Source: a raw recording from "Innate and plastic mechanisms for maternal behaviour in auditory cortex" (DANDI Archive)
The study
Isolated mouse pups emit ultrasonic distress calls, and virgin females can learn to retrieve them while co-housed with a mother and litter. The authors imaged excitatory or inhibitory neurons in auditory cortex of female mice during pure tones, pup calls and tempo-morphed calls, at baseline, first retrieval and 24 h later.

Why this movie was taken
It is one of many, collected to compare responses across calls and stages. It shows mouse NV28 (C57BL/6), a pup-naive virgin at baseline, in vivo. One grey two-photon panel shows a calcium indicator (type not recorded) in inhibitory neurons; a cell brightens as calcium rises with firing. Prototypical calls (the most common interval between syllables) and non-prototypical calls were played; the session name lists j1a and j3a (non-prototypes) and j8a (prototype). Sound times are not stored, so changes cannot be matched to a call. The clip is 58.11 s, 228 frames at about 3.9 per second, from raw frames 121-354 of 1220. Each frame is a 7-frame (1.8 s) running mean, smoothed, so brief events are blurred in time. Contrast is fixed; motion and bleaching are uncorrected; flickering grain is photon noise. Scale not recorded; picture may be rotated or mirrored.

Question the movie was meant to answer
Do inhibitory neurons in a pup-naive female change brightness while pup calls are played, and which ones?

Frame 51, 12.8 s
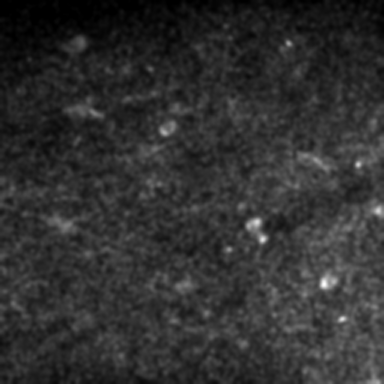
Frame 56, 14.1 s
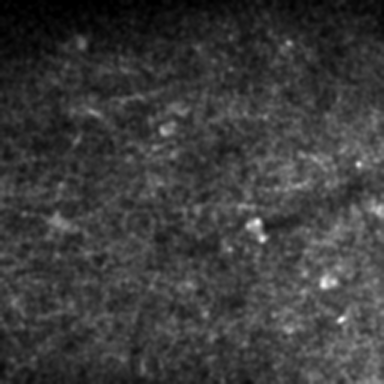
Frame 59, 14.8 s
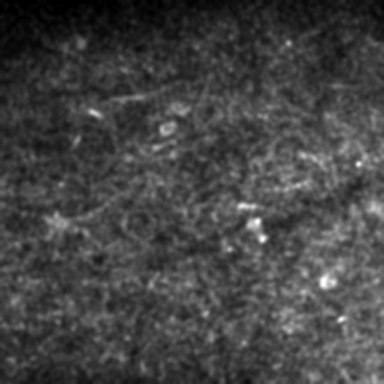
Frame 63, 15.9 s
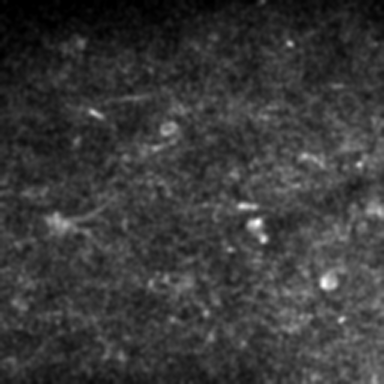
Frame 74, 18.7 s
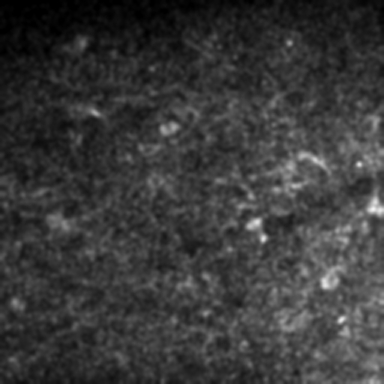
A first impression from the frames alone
Field-wide neuropil pulse whose length equals the averaging window, so the real event may last only one or a few raw frames. Seen: the background and many thin segments are much brighter at 14.8 s than at 13.1 s and lower again by 15.9 s, while the two-lobed and round somata change little. The notes place rise and fall one 1.8 s window apart. Inference: a seven-frame mean stretches a very short event into such a plateau, so the true event could be much larger and briefer than displayed. A synchronous volley in labelled dendrites and axons would fit, and the star-shaped soma peaks afterward. A stray-light flash or brief gain change must be excluded. Against uniform stray light, the dark edge stays dark and particular processes gain contrast; against a gain change, the bright somata do not scale up.

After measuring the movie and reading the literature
Brief whole-field glow among inhibitory nerve fibres
Once in a one-minute recording from a mouse hearing pup calls, the faint background around labelled inhibitory neurons lit up across the whole picture in about a quarter of a second and faded over about a second, while the brightest cell bodies and spots did not brighten beyond their usual flicker.

What could not be tested comes first. There is no stimulus or behaviour timing, no depth information and no true raw frames. So neither the trigger nor a brief axial movement can be settled, and what follows rests on one main event in one animal.

What is seen. Between 13 and 16 s the field mean rises from 173 to 261 units, the clip's largest event, in 99% of tiles. Of 49 compact structures, local background rose around all 49. Beyond that background 13 gained, 36 did not, and 0 of the 11 brightest somata and spots did. The 13 are dim, and detecting them on the same clip favours risers. The star-shaped soma, which the first reader noted and I first accepted, gained no more than its usual fluctuation. The observation holds.

Could averaging have made it? The flat plateau, yes; the brightening, no. Differences of a seven-frame mean give raw frame n minus raw frame n-7. They show a start in raw 57, a jump in 58 and a decline over about five frames. A step with exponential decay fits (rms 1.9) far better than a one- or two-frame pulse (11.8). So the first reader was right that the event is larger than displayed, roughly a doubling, but it is a decaying transient lasting over a second, not a very short pulse.

The scan gives a finer clock. In five of six movies columns are scanned left to right, with bootstrap intervals above zero even when the event is removed; the sixth is uninformative. Stitched columns show a rise over about 0.27 s. Decay is 0.58 s in this fit and 1.0 s in the frame fit, so it is only roughly known.

Optics. An equal-offset flash is contradicted by the dark areas. A gain step is contradicted by 10 of 11 bright structures, although the smoothed field rose nearly in proportion to brightness and gain coefficients were raised, at about 2 sd, in raw 57 and 62. Displayed in-plane shifts are about 0.3 px, but single-frame shifts below about 1 px would escape. Vessel-like gaps brightened, so part of the light is out of focus.

Meaning. A synchronous calcium transient in inhibitory processes is the likeliest reading (about 82%), inferred. Some field-wide rise occurs in five of five other movies, but only one of five covers 90% of tiles.

Novelty. Field-filling interneuron neuropil bursts are published for striatal cholinergic cells, and coherent cortical neuropil for V1. Only place and cell class would be new. The source paper could not be opened. A new case of a known kind, of modest interest.

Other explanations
Axial or other brief brain movement, about 10%, not testable for z. Displayed in-plane shift within about 0.3 px; single-raw-frame fits scatter with sd 0.8-1.0 px and event values reach 2.6 px, within the clip's range, so small shifts are not excluded. Against: bright structures unchanged, 0 of 11, and one-second decay.
Laser or detector gain step, about 3%. Predicts proportional gain: 10 of the 11 brightest gained less than a gain step predicts, the star soma more. For it: near-proportional smoothed field.
Stray light or offset, about 2%. Darkest decile gained 27, brightest 111 units; no sharp edge in the stitched scan.
Running-mean stretching of a one- or two-frame pulse, rejected: rms 11.8 against 1.9.
Travelling wave from the right, under 5%: explained by scan order.
Hemodynamic change, under 2%: too fast and positive (established knowledge).

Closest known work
Nearest: PMC6338468, passages read. GCaMP6s only in striatal cholinergic interneurons; rapid neuropil bursts fill the field, decay slowly, precede somata. Same: one labelled interneuron population and fast-rise slow-decay field-wide neuropil. Differs: striatum, one-photon endoscope, freely moving. Left as new: only the place and cell class (inhibitory neurons, auditory cortex, two-photon), in one event.
PMC5519560, passages read: V1 two-photon neuropil coherent over at least 200 um, more reliable than somata, vessel-lumen contamination about 0.6. Differs: visual cortex, mixed neurons.
PMC10238096, passages read: cholinergic/noradrenergic axons broadly synchronous with movement and arousal. Differs: other axons.
PMC6428725, passages read: CA1 interneuron dendrites, local and soma-synchronous transients; single cells.
PMC8360660, passages read: coactive putative L1 neurogliaform cells, anaesthetised rat S1.
PMC9950142, passages read: excitatory neuropil calcium tracks LFP under anaesthesia.
PMC10216262 and PMC6751373, not opened: arousal or movement with SOM or VIP cells in auditory cortex.

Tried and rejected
Pulses of one to three frames and a five-frame box. Row scanning and reversed columns: rms 0.138-0.155 against 0.110 for left-to-right columns. Regular playback rhythm: irregular intervals of 3.3-7.7 s and one weak autocorrelation bump near 3.7 s in the main movie only. Shared fine pattern across field events: inconclusive. My earlier statement that the star soma and the nearby segment truly joined: withdrawn, z 0.8 and 1.9. Named ROIs of a check were displaced by the contact-sheet title strip and are not used, except the dark top-edge and decile values, which do not depend on them. A search for auditory-cortex neuropil was refused at the limit.

